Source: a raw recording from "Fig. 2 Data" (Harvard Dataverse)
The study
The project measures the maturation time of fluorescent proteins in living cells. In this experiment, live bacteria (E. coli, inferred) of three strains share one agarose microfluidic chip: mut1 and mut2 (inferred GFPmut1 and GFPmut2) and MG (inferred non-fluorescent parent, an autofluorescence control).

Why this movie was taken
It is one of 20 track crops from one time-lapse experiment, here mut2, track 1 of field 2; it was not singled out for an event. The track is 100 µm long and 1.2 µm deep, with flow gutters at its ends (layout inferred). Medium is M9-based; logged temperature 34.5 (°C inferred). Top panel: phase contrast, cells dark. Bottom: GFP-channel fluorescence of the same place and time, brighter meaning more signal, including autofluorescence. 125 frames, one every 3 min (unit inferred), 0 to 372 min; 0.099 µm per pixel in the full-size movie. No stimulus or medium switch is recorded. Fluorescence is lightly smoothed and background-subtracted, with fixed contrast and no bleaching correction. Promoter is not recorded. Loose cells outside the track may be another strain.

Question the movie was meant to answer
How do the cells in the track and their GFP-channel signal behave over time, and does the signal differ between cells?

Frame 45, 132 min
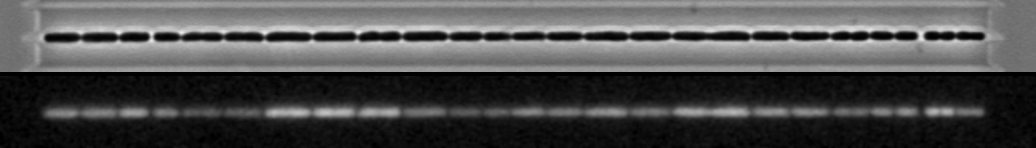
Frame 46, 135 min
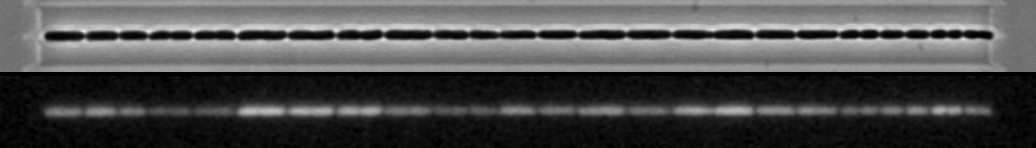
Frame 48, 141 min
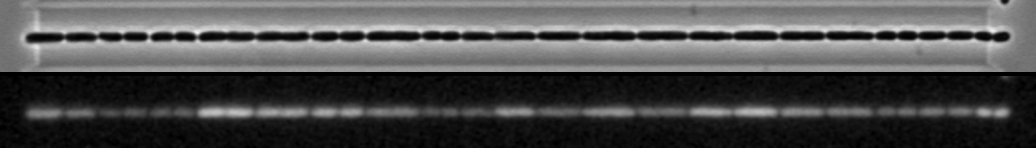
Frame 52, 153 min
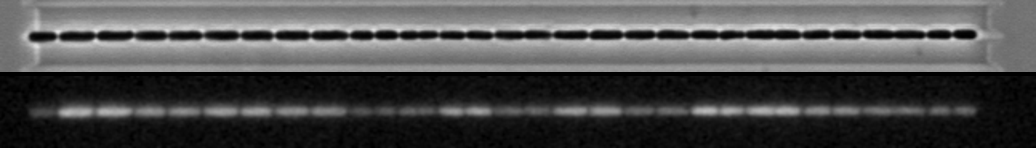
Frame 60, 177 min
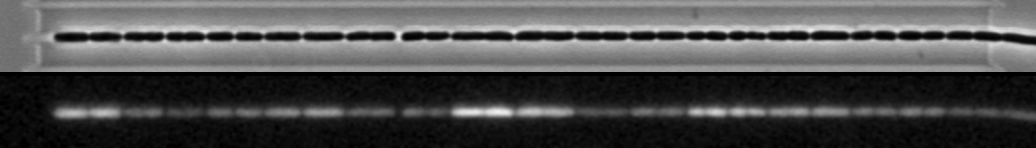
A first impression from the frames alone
One dim rod appears to found a clan of about 16 rods that stays dim for roughly 110 min beside a persistently bright clan. Seen: in the close-ups one dim rod at 132 min becomes two by 147. The wide views show about four at 177, eight at 213 and roughly sixteen at 243 min. The clan stays clearly dimmer than the adjacent bright families, and the bright/dim border hardly moves until about 243 min. Known: with stable GFP, passive carry-over halves with each doubling, and expression fluctuations in E. coli often decay within about a generation. Inference: contrast lasting three to four generations suggests a slowly varying production state, such as a regulator level, gene or plasmid copy number, or a metabolic state. It would not come from carry-over of old GFP. The eventual rise of some clan members argues against a fixed genetic difference.

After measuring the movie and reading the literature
Dim bacterial family confirmed, chance expression noise could suffice
One slightly dim bacterium really did give rise to a block of sixteen dim relatives over about two hours, and simulated tracks with ordinary, short-lived memory of protein production make a family this dim in roughly one movie in six, so no special long-lasting state is needed, although none is excluded.

In a one-lane track bacteria cannot pass each other, so a family stays a contiguous block and its history can be read directly. I segmented every septum and linked rods through time. The claim holds for this one clan: the rod at x 628-671 at 132 min becomes 2, 4, 8, 15 and 16 rods at 147, 180, 210, 240 and 246 min, 3.5 doublings of about 33 min. It is 1.5 times dimmer than its right-hand neighbour at the start, 2.5 times at 198 min and 1.9 times at 246 min. Its edges sit at septa and move with the cells, and the one no-GFP control has no such clan. The founder was only mildly dim, with 7 of 25 other rods dimmer, and the clan spreads to the far gutter, not the close one.

The reader was right that leftover GFP alone fails: the deficit deepened, and production was about 4-5 units against 8-12 in the right-hand bright clan from 132 to 207 min. That two-generation low spell is the main evidence for a slow state. Also against a short memory, the mut1 movie kept a production correlation of 0.26 at 81 min and FOV004-001 kept 0.17.

For a short memory, production correlation in this movie falls to 0.20 at one generation and 0.01 at 81 min, and it is near zero by one generation in two more mut2 movies. The decisive test is chance. Simulated tracks of this length with 10-20 min production memory contain a clan this dim in 16-20% of movies, and a loosely dim clan with three low-production windows in 15-17%; the strictest joint match falls to 2-13%. By the looser rule, 62-77% of simulated movies have a dim clan, whereas I found 2 of 5 real GFP movies, so there is no excess. The simulated tracks hold more founders than the real one and the thresholds were chosen after seeing the clan; longer memories are not excluded by this test.

By 204-231 min the clan made GFP at 6.5 units, no less than the bright neighbour's 5.2. The later contrast is inferred to be residual protein, sharpened by the bright clan's slower growth (0.015 against 0.022 per min). Quarter-families diverged, one recovering while another dimmed.

The nearest paper, PMC10359894, already describes contiguous sub-lineages of similar promoter activity persisting for several generations in linear agarose grooves. The source paper could not be read. The molecular cause is untested and the promoter unknown: a real example of inherited expression noise, for which an exceptional state is neither needed nor excluded.

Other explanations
1) Slowly varying regulator, metabolic or copy-number state lasting 3-4 generations (first reader). For: three low-production windows; long production tail in the 1 mut1 movie. Against: pooled production memory here gone by 66-81 min; clan production no lower than the bright clan's by 204-231 min; sub-clans diverge. Not excluded. About 0.15. 
2) Passive carry-over of old GFP alone. Against: the deficit against other rods grew (-72 to -234 counts) where carry-over would halve it each generation, and production was lower. Excluded as sole cause; contributes to persistence. 
3) Growth-rate differences. The right bright clan grows more slowly (0.015 against 0.022 per min), adding contrast; the left bright clan grew as fast as the dim one (0.022-0.024) yet was brighter. Contributory; about 0.1 as main cause. 
4) Fixed genetic difference, plasmid loss or stray MG cell. Against: well above MG autofluorescence, partly recovers. About 0.02. 
5) Illumination, focus, bleaching, background. Against: edges at septa move with cells; MG shows no such clan. About 0.01.

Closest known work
Nearest: PMC10359894 (opened; Guet, Cluzel and others 2023). Same: E. coli linear micro-colonies in agarose grooves; contiguous sub-lineages share promoter activity, differ from neighbours, and persist over several generations, read as inherited promoter state. Differs: mar promoter on a low-copy plasmid, strongest at 1 mM salicylate, and its authors argue against random switching; here no inducer is recorded and short-memory noise can suffice. Left as new: only the instance in this strain and the production and growth numbers. 
PMC7932692 (opened in passages; Vashistha and others 2021): sister cells; GFP concentration memory of about two generations or less, cell-cycle memory up to about 10. Differs: LB, plasmid reporter, sister pairs rather than clans. 
PMC6345792 (abstract only): theory of expression noise in lineage trees. PMC6418128 (abstract only): mammalian lineages. PMC9388096 and PMC7002133 (cited there; not openable). That E. coli expression noise often lasts about one cell cycle is established knowledge; I did not open the original papers.

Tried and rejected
Links beyond frame 84 (boundary slips at frame 85). Position-corrected correlations in FOV003-005 and FOV004-001 (position fit dominated by chain ends, sd 0.68 and 1.15). The left clan's last production window (cells leaving gave a negative rate). MG long-lag values (weak signal; a bright object and gap late in the movie). Empirical clan fractions (25% of founder-frames here) are overlapping ancestors, not a p-value. A first track simulation with 10 main-length repeats per setting was too small and was replaced by 100 repeats. Not run: all 20 tracks, since only 6 movies were decoded; reporter copy number, which needs recovered cells.

